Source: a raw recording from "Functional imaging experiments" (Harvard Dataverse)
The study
Two-photon imaging of one mushroom body output neuron type (MBON03, MBON04 or MBON22) per fly in 27 tethered Drosophila, each recorded in five 5-minute trials. Housing and exposure to a second, freely moving fly vary between flies.

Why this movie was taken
It is epoch 5 of 5 (2 h after epoch 3) from an adult female, head-fixed on an air-supported ball, inferred from "iso-alone" to be single-housed and never given a second fly. Epoch 1, alone, is this fly's control. Neurites of MBON22 (MBON-calyx) are filmed in a single plane. Top, green: GCaMP6s (calcium). Middle: GCaMP6s dF/F, black (0 or less) through purple and orange to pale yellow (1 or more); F0 is each pixel's 20th percentile in this movie, with dim pixels damped. Bottom, magenta: tdTomato, calcium-insensitive. 0.386 µm/pixel; orientation unknown. 300 frames, 1.00 s apart, each a mean of 8 raw frames; aligned on tdTomato, smoothed, exposed edges filled by reflection. Contrast is set per movie. No timed stimulus; walking is not shown. Drift, deformation and bleaching are uncorrected, so changes shared with tdTomato may not be calcium. The authors excluded the first minute because scanning onset appeared to affect fluorescence.

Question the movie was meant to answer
Does calcium in MBON22 neurites change over five minutes in a fly kept alone, and if so where and when, and is any change absent from tdTomato?

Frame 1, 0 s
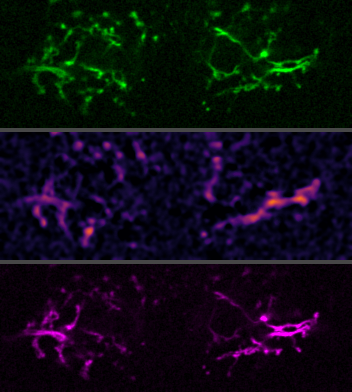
MBON22 is a mushroom body output neuron with one cell per hemisphere. Its dendrites fill the calyx, pedunculus and lateral horn, and its terminals reach the crepine on both sides of the brain [PMC4273437]. The two beaded arbors here face each other across a narrow gap, with centres only about 66 µm apart. Left and right calyces should lie much further apart, so these are probably crepine terminals on either side of the midline. If so, each arbor may hold branches of both MBON22 neurons, and calcium mainly reports spikes reaching the terminals. GCaMP6s follows with a decay of about a second or more, and tdTomato reports how much neurite is in the plane. With no companion and no timed stimulus, the recording probes ongoing activity, which might follow walking or internal state.

At the start, GCaMP6s sits about a third above its own low baseline in the tdTomato-rich branches: the paired thick branches of one arbor, the finer process continuing from them, and the other arbor's main trunk and some twigs. One limb of the neighbouring loop is also up. This could be patchy calcium, but the raised branches are also rich in tdTomato, so a slight focal shift, later bleaching or the scanning-onset effect could explain it. One frame cannot decide.

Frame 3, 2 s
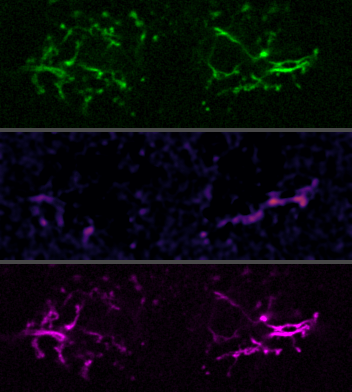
GCaMP6s falls quickly throughout both arbors, while tdTomato loses far less. In the tdTomato-rich branches, including the paired thick branches and the other arbor's trunk, most of the fall comes in the first second. In the tdTomato-poor branches, including the loop and many twigs, GCaMP6s falls by about a quarter within 2 s and ends below its own baseline. A focal shift or loss of neurite from the plane is therefore a poor explanation for most of it.

Scanning onset is the likeliest cause, either as a brief response of the fly to the laser or as reversible dimming of GCaMP6s itself. Falls within the first few seconds also open this fly's earlier recordings, which makes a chance bout of activity ending here less likely. Clearance of calcium after real activity could still contribute.

The paired thick branches and their continuation stay slightly raised. That leftover elevation may be slower local calcium, or a gradual drift or bleaching that sets their baseline lower later.

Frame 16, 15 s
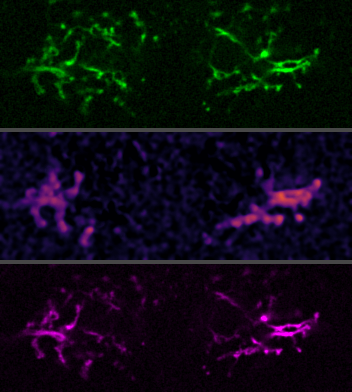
Calcium in the tdTomato-rich branches of both arbors climbs after the initial fall. GCaMP6s there fluctuates at a low level until about 8 s, then rises to nearly 50% above baseline by 14 to 15 s in the paired thick branches, their continuation and the other arbor's trunk and side branches. tdTomato declines slightly over the same seconds, so neither extra neurite entering the plane nor bleaching can produce the rise. The leftover elevation I noted at 2 s was therefore not simply a slow baseline drift.

The loop, the round swelling and other quiet-looking branches also recover. GCaMP6s in the tdTomato-poor branches, about a quarter below baseline at 5 to 8 s, has nearly returned to baseline by 15 s. A recovery this widespread probably belongs to the reversal of the scanning-onset effect. The larger rise above baseline in the tdTomato-rich branches could be calcium from spiking or other input, or a delayed response to scanning, which is still possible this early.

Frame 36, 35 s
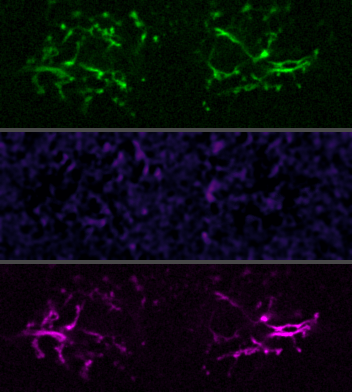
Calcium in the tdTomato-rich branches rises and falls in step in both arbors, rather than building to a plateau. GCaMP6s dips to about half its 15 s level by 19 s, is high again at 22 to 25 s, low at 28 s and at baseline by 35 s. tdTomato barely changes across these steps, so calcium probably rises with bouts of spiking and is cleared between them. Repeated bouts fit a single scanning-onset transient poorly, though this is still the first minute.

The apparent recovery at 30 to 32 s is different. The tissue moves through the plane: tdTomato gains in the trunk and changes outline in the paired branches, and the limb of the loop brightens in both proteins. Little of that rise needs calcium.

The branches with strong GCaMP6s but little tdTomato, present in both arbors, behave differently. From 28 to 35 s they creep up as the tdTomato-rich set falls, and their tdTomato does not rise to match. That suggests two sets of neurites with separate timing, perhaps two cells that each reach both sides.

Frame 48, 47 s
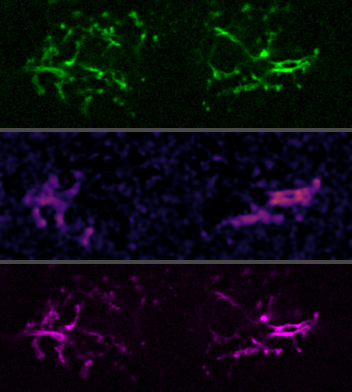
Calcium rises again in the tdTomato-rich branches of both arbors at the end of this interval, just after a tissue movement that only resembles activity. These branches are at or below baseline at 37 s. From 39 to 41 s, apparent rises break out along the looped branch, in scattered beads and in fragments of the thick branches, with dark losses beside them. tdTomato changes too: the loop becomes clearer, the trunk brightens and the paired branches change outline, so the brain probably shifted or tilted through the plane, as it did around 31 s.

By 43 s the tdTomato pattern is largely restored. At 45 and 47 s GCaMP6s is raised along the tdTomato-rich branches on both sides without a tdTomato gain, so this is probably calcium. The tdTomato-poor branches run the other way: they are raised around 37 s and again at 43 to 45 s, then fall below baseline by 47 s. The movement may reflect a behaviour that also drove MBON22, but one such sequence could be coincidence.

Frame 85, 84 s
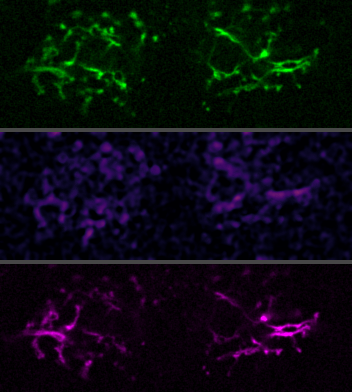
Calcium in the tdTomato-rich branches passes through several shared bouts, and the other set of branches then brightens. At 50 to 51 s GCaMP6s jumps to about 50% above baseline on both sides. The brain shifts through the plane at the same moment, so the brightest spots at 51 s are partly movement, but the rise at 50 s exceeds the tdTomato gain. After a dip at 53 to 54 s, GCaMP6s climbs steadily to about 60% at 62 to 64 s while tdTomato stays level, apart from a small shift at 64 s. It is already falling at 66 s and is low by 71 s, then flickers up near 73, 76 and 79 to 80 s. Bouts after the first minute cannot be blamed on scanning onset alone.

From 78 s the tdTomato-poor branches rise in both arbors and are highest near 83 s, about 15% above baseline, including the looped branch and many beads facing the other arbor. tdTomato shows no matching gain, so this is probably calcium. The tdTomato-rich set is only weakly raised at 84 s. This strengthens the idea of two separately timed sets, each spanning both sides. The beads and loop limb that were up near 66 s are better explained by the plane, which was slightly shifted then.

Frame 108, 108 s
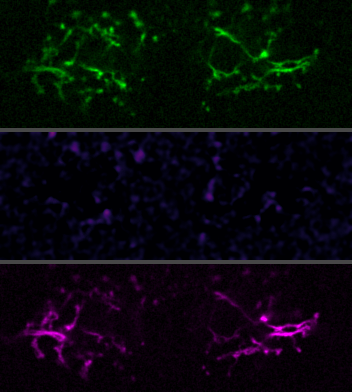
Calcium in the tdTomato-rich branches of both arbors is modestly raised through much of 91 to 102 s, then collapses. Two apparent peaks, at 91 to 92 s and 98 to 100 s, coincide with shifts of the brain through the plane. tdTomato gains in the same branches, the paired branches brighten at their ends, and the loop limb and peripheral beads appear in both proteins. Those peaks and beads are therefore largely movement. The calcium is clearer between and after them: the main branches are evenly raised at 96 to 97 s and again at 101 s, when the outline is back to normal.

From 102 to 103 s GCaMP6s drops to baseline on both sides with a much smaller tdTomato loss. A fall this fast fits spiking stopping and calcium being cleared at the sensor's speed. By 108 s the tdTomato-rich branches sit slightly below baseline, although the plane has shifted again and tdTomato is up, so calcium there is probably lower still.

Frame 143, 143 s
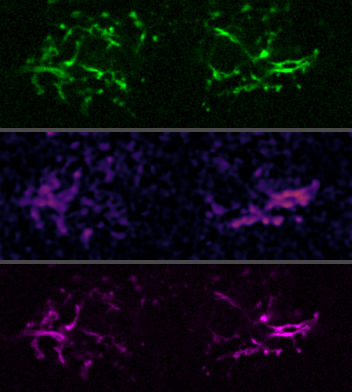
Calcium in the tdTomato-rich branches falls well below its usual low level, recovers slowly, then rises on both sides at once. GCaMP6s dips at 109 s and again near 117 s, and reaches its lowest value at 123 s, roughly 40% under baseline in the paired branches and in the other arbor's trunk. tdTomato there loses only a few percent, and the tdTomato-poor branches do not dim, so neither focus nor a field-wide loss of light explains it. MBON22 spiking has probably paused, or an inhibitory input has pushed its resting calcium down; the movie cannot tell which.

From 123 s GCaMP6s recovers within about 4 s to near baseline, then creeps up until 140 s. It climbs to about 35% above baseline by 143 s, with tdTomato almost unchanged, so spiking has probably resumed.

The tdTomato-poor branches are slightly raised on both sides at 125 s, just after the other set's deepest trough, without a clear tdTomato gain. This again favours separate timing. Their loss at 129 to 130 s, with one limb of the loop brightening, is a depth shift shared with tdTomato.

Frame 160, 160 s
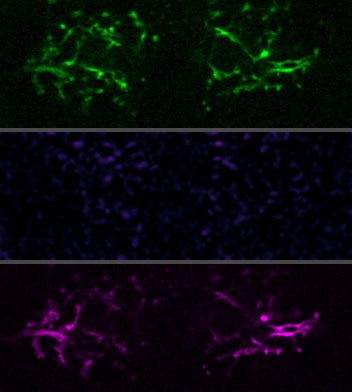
Calcium in the tdTomato-rich branches of both arbors comes in three quick shared bouts, then collapses. GCaMP6s peaks near 144, 148 and 155 s at about 40% above baseline, with dips at 146 and 152 s, and falls to baseline between 155 and 160 s. tdTomato changes by only a few percent, so this is probably calcium. The stepwise fall fits spiking tapering off, with calcium cleared at about the sensor's speed. Such quick repeats after a long trough suggest that bouts cluster, perhaps with a behavioural or internal state, which is not shown.

The tdTomato-poor branches keep their own timing. They dip to baseline at 144 to 146 s, while the first bout is still high in the other set, and recover by 148 s. They are most raised at 157 to 158 s, when the other set is already falling. The two sets can therefore be up together for some seconds without sharing a rhythm.

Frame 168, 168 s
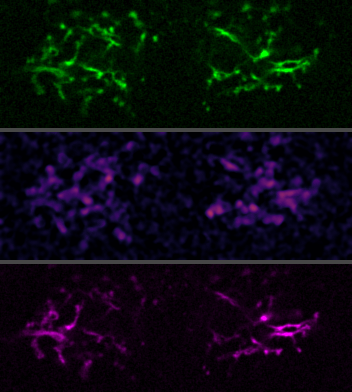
Calcium in the tdTomato-rich branches of both arbors rebuilds from baseline over about 4 s, dips briefly and rises again. GCaMP6s lifts from 161 s and is moderately raised on both sides at 164 s. At 165 s it appears to surge along the paired thick branches, their continuation and the other arbor's trunk. The brain shifts through the plane in that second: tdTomato gains nearly 10% in these branches, the loop limb brightens, and the tdTomato-poor beads go dark. The surge is therefore about half movement, added to a real calcium rise. By 166 s the outline is back and GCaMP6s is low again, so calcium also fell somewhat.

At 167 and 168 s GCaMP6s rises once more in the tdTomato-rich branches and, more weakly, in the tdTomato-poor branches of both arbors. tdTomato is close to its level before the shift, so this broad rise is mostly calcium in both sets, although a small depth difference may sharpen some beads.

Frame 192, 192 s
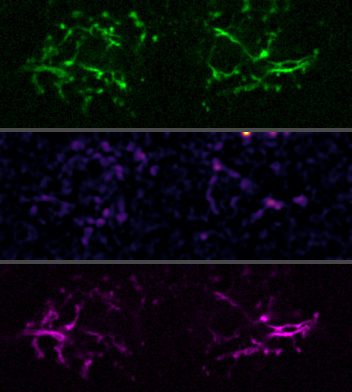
Calcium in the tdTomato-rich branches of both arbors fluctuates rather than holding steady, then subsides. GCaMP6s is high at 169 s, drops near baseline at 173 s and is raised again at 175 to 177 s. It then declines to baseline by 182 to 183 s, as spiking stops and calcium is cleared.

The bright 180 s pattern interrupts this decline mainly because the brain shifts through the plane. tdTomato gains about 10%, the thin arc of the loop appears and the beads at its base fade. Further shifts at 186 to 187 s and 192 s produce weak signals on the paired branches that tdTomato shares, so these small remnants are mostly movement. Calcium is lower at 184 and 188 s than at 176 s in frames of similar outline, so the fall itself is real.

The tdTomato-poor branches on both sides stay about 12% above baseline from 182 to 191 s, while the other set is quiet. The bead-arc swap follows depth, but this persistent elevation does not, so it still favours separately active neurites.

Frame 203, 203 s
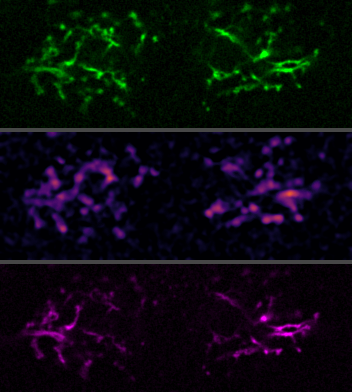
Calcium in the tdTomato-rich branches of both arbors sinks well below its usual low level, then climbs quickly. From 194 to 197 s GCaMP6s falls to about 24% under baseline, on the paired branches and on the other arbor's trunk. tdTomato loses only a few percent, and the tdTomato-poor branches stay slightly raised throughout, so the trough is not a loss of light or of neurite. It resembles the deeper trough at 123 s, and again suggests that spiking pauses or that inhibition lowers resting calcium.

GCaMP6s rebounds at 198 to 199 s, partly helped by a shift through the plane that brightens the thin arc of the loop, and is near baseline at 200 to 201 s. It then rises at 202 s and is about a third above baseline by 203 s along the paired thick branches, their continuation and the other arbor's trunk and side branches. tdTomato does not rise with it, so spiking has probably resumed strongly. A rise soon after the deepest point could be a rebound from inhibition, or simply the next bout.

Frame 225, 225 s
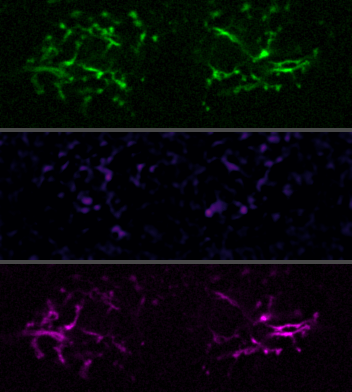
Calcium in the tdTomato-rich branches of both arbors builds further in a sustained run of bouts, then subsides. GCaMP6s reaches 45 to 50% above baseline near 204, 207 and 211 s, with shallow dips between, and falls in steps to slightly below baseline by 223 to 225 s. tdTomato in these branches is nearly as strong at 225 s as at 203 s, so this is probably calcium. The decline seems slower than the earlier collapses, perhaps because spiking tapers off rather than stopping at once.

Movement obscures part of the fall. At 214 to 216 s the thin arc of the loop replaces the beads at its base, and tdTomato gains in the paired branches, whose hottest parts are probably exaggerated. By 218 s the pattern resembles 210 s but is much weaker, so calcium really fell.

The round swelling and the tdTomato-poor branches on both sides also rise, to about 20% near 205 to 211 s, without a tdTomato gain, and are back near baseline by 224 s. The two sets overlap in this bout, perhaps through a common drive or state.

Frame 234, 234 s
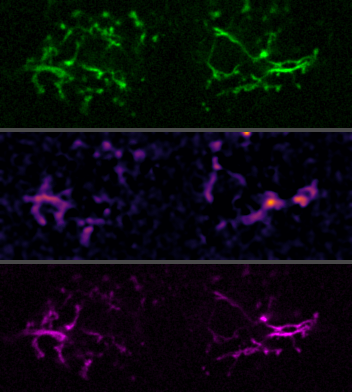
Calcium in both MBON22 arbors stays near baseline for about 8 s, then probably rises abruptly in a new shared bout, just as the tissue moves. Between 225 and 233 s only scattered beads flicker, apart from a faint lift along the paired thick branches at 231 s that is gone by 233 s. Within about 1 s GCaMP6s then rises along the other arbor's trunk and side twigs and along parts of the paired branches and their finer continuation.

The thin arc of the loop appears at the same moment in tdTomato too, and the ring-shaped twig blurs, so its rise is mostly a depth change. The hottest spots, at the inner and outer ends of the paired branches, may be exaggerated by their altered outline. However, a similar outline at 192 s left only small remnants, so movement alone poorly explains a rise in both arbors. Another coincidence of movement and calcium, as at 39 to 47 s, hints at a behavioural link, but walking is not shown.

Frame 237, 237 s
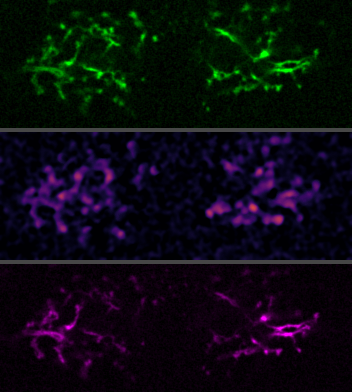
Calcium in the tdTomato-rich branches of both arbors dips for about a second, then rises more broadly. As the thin arc of the loop fades and the tissue returns toward its earlier depth at 235 s, the paired thick branches and the other arbor's trunk and twigs remain as raised on average as at 234 s, but more evenly. The 234 s rise was therefore largely calcium, while its hottest spots and the arc were mainly movement. GCaMP6s falls back to about 10% above baseline at 236 s without a comparable tdTomato loss, so spiking probably paused and calcium was cleared.

At 237 s GCaMP6s rises again on both sides to about 30%, matching its 235 s level but spread more widely. It now includes the round swelling, the beads at the loop's base and many tdTomato-poor twigs. tdTomato in the main branches has, if anything, declined slightly, so renewed spiking is likely. The tdTomato-poor twigs rise more weakly, and a small depth shift may add to their signal.

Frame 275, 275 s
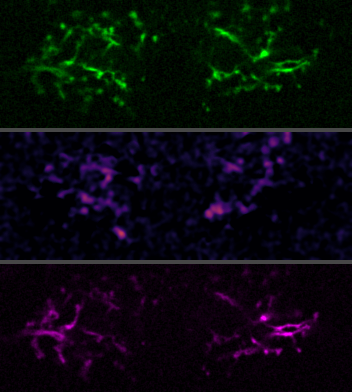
Calcium in the tdTomato-rich branches of both arbors goes through a run of strong shared bouts, then sinks. GCaMP6s peaks near 239, 246, 253 and 258 to 260 s, at roughly 40 to 50% above baseline, dipping at 244, 251 and 256 s. Each dip comes and goes within a few seconds without a tdTomato change to match, so spiking probably stops and restarts repeatedly. The patchy hot spots at 262 s are different: tdTomato dims and the plane tilts toward the beads then, although the underlying signal is still raised. GCaMP6s is near baseline by 267 s and, after a small bump, reaches about 10% below it at 275 s.

tdTomato in these branches has also fallen by about a tenth since 245 s, so much of the sub-baseline reading may be drift or bleaching; calcium is low rather than exceptionally low. The tdTomato-poor branches on both sides stay about 10% above baseline at 275 s while the other set is quiet. Their tdTomato has not risen, which again fits neurites with their own timing.

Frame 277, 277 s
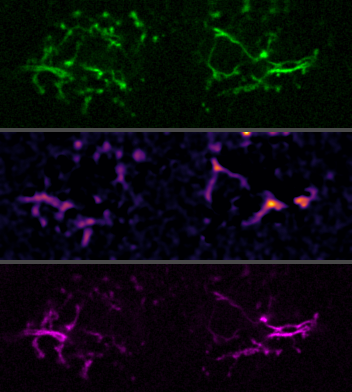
The brain probably shifts through the imaging plane between 276 and 277 s, and this explains most of the apparent MBON22 rise. At 276 s both arbors are still quiet, and the bead signal at the loop's base weakens while tdTomato hardly changes. Within the next second, the thin arc of the loop appears in both GCaMP6s and tdTomato, the beads fade, and the paired thick branches change outline. GCaMP6s is hottest at the inner and outer ends of those branches, where it was hottest during the 234 s movement, while the stretch between stays near baseline. A shared calcium bout would be expected to fill the branches more evenly.

The other arbor's trunk and lower twigs also rise, but tdTomato is clearer in the trunk too. Across the tdTomato-rich branches, GCaMP6s gains only slightly more than tdTomato, so any calcium entry superimposed on the movement is small.

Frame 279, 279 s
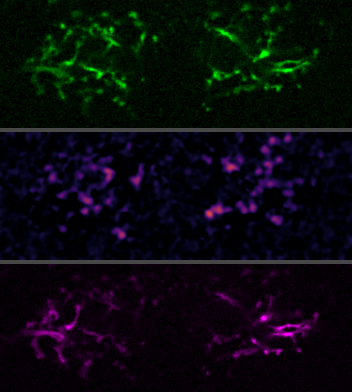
The brain swings back through the imaging plane to its usual depth, so most of this change is movement, with some MBON22 calcium probably beneath it. At 278 s the thin arc of the loop fades and the hot ends of the paired thick branches give way to a weaker, more even rise along their length, with the other arbor's trunk also modestly raised. That even filling on both sides is what I would expect of a shared calcium bout, although depth is not yet fully restored.

By 279 s the main branches read near baseline on both sides, but tdTomato falls by about as large a fraction. The drop within that second is therefore movement rather than calcium clearance, and the small calcium rise seen at 278 s probably persists. The tdTomato outline now matches that at 274 to 275 s. The loop-base beads and the twigs above the round swelling return with it, several of them clearer in tdTomato, so their reappearance says little about calcium.

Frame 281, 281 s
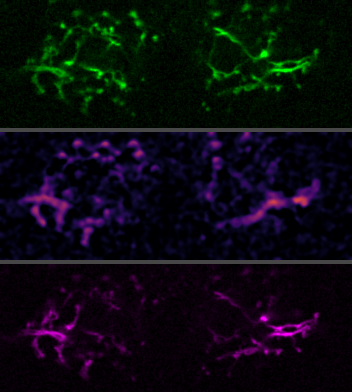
The brain swings through the imaging plane once more, so most of this change is again tissue movement, perhaps over a modest MBON22 calcium rise. At 280 s the plane stays near its 279 s depth: the main branches on both sides read near baseline, while the loop-base beads and a ring of twigs in the other arbor strengthen.

Within the next second those beads and twigs fall away and the thin arc of the loop reappears, faintly in tdTomato too. GCaMP6s rises along the paired thick branches, their finer continuation and the other arbor's trunk and side branches, but tdTomato also sharpens in the trunk and continuation. The rise is again hottest toward the inner and outer ends of the paired branches, much as at 277 s, as a return to a similar depth would predict. The fairly even filling of the continuation and trunk would also fit shared calcium entry, but only frames at a steady depth could separate the two.

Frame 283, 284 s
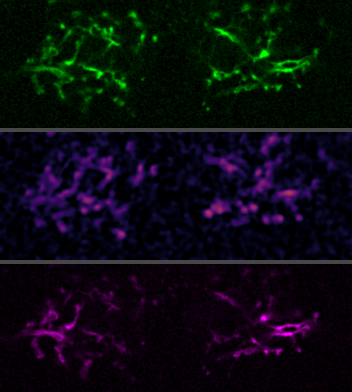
The brain holds nearly the same depth until 283 s, then swings back within about 1 s, and this exposes a modest MBON22 calcium rise that outlasts the movement. With tdTomato outlines almost unchanged from 281 to 283 s, GCaMP6s eases only slightly along the continuation and inner paired branches and stays raised in the other arbor's trunk.

At 284 s the thin arc fades in both proteins, the loop-base beads return, the loop's upper limb thickens and the trunk dims. The paired branches are now hottest between the ends that were brightest before, a reversal that comes from the depth change. Yet GCaMP6s in the tdTomato-rich branches of both arbors is still about 20% above baseline, whereas at 280 s, at a similar depth, it was at baseline. tdTomato gained only a few percent between those times. The calcium rise I suggested at 281 s is therefore probably real, though much smaller than the hot spots implied.

The tdTomato-poor branches and the round swelling rise too, but a large part of that step comes from the return to this depth.

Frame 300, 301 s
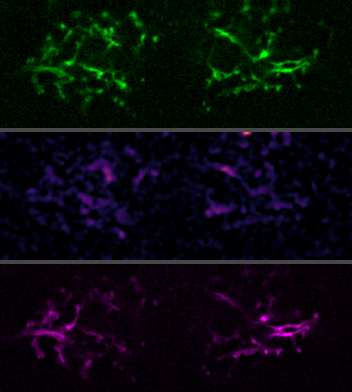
Calcium in the tdTomato-rich branches of both arbors goes through one last strong bout and ends near baseline. GCaMP6s ebbs at 287 s while tdTomato looks much as at 284 s, so the broad elevation at 284 s probably included calcium. It then rises within about 3 s and stays 30 to 40% above baseline from 289 to 294 s along the paired thick branches, their continuation and the other arbor's trunk. tdTomato falls slightly meanwhile, so this bout is as well supported as the earlier ones. Hot spots with dark gaps at 292 to 295 s, including beads and the round swelling, suggest a small tilt added to it. GCaMP6s declines from 294 s; a weak return at 298 s comes with a depth shift, and the signal is at or just above baseline by 301 s, as clearance would predict.

Over five minutes, this solitary fly's MBON22 neurites show repeated bouts and troughs, in step on both sides, rather than a clear steady trend. tdTomato fades by more than a quarter in these branches, so a slow change in calcium cannot be judged. Movement recurs from about 30 s onward and adds to several peaks, but well-supported bouts continue to the end. Their cause remains unknown without walking data.

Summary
MBON22's dendrites lie in the calyx, pedunculus and lateral horn, and its terminals reach the crepine on both sides [PMC4273437]. The two beaded arbors filmed here, about 66 µm apart, are probably those terminals, so GCaMP6s mainly reports spikes arriving there. After a fall at 0 to 2 s, which scanning onset probably explains, calcium in the tdTomato-rich branches went through repeated bouts and troughs, matched on both sides. Peaks came near 15, 22 to 25, 50 and 62 to 64 s. It then sank from 103 s into a trough, deepest at 123 s, where GCaMP6s fell about 40% below its usual low level. Three bouts followed at 143 to 157 s, weaker ones at 164 to 177 s, a brief second trough at 197 s, and strong runs at 203 to 213, 237 to 262 and 288 to 294 s. Some falls took 1 to 5 s, fitting clearance near the sensor's speed. A second set of branches, poor in tdTomato and also present on both sides, followed its own time course. Brief shifts through the plane recurred from about 30 s, adding to peaks at 31, 51, 91, 98 to 100, 165, 180 and 234 s and dominating 39 to 41 and 277 s. The source of the drive is unknown.

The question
Yes: calcium changes in this solitary fly's MBON22, as recurrent bouts and troughs rather than an established steady trend. The changes are clearest along the paired branches and their continuation, and in the other arbor's trunk and side branches. The best cases after the excluded first minute are the bouts at 62 to 64, 143 to 157, 203 to 213, 237 to 262 and 288 to 294 s and the troughs at 123 and 197 s, none of which tdTomato reproduces. tdTomato fades by more than a quarter in these branches, so slow calcium change cannot be judged. One fly cannot reveal an effect of isolation.

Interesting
First, two sets of neurites each span both arbors. Once shared tdTomato and depth changes are removed, each set is nearly identical on the two sides (correlation 0.99 for the tdTomato-rich set, about 0.9 for the tdTomato-poor set), while the two sets hardly correlate (about 0.1). The same split appears in this fly's epochs 1, 2 and 4. The simplest reading is two cells with different reporter balance, perhaps the left and right MBON22, each sending terminals to both sides. Another labelled cell type or separate compartments remain possible. I am confident of the split, less so of its cause. Labelling one MBON22 at a time would decide.

Second, GCaMP6s in the tdTomato-rich set sinks far below its low level at 123 and 197 s while the other set holds. Spiking may pause, or inhibition may lower resting calcium. Recording voltage, or silencing candidate inhibitory inputs, would separate these.

Third, some bouts accompany or follow tissue movement (39 to 47, 50 to 51 and 234 s). MBON22 might track walking or arousal, but after allowing for tdTomato its calcium shows no overall relation to momentary depth shifts, so my confidence is low. Aligning calcium with ball rotation would test this.

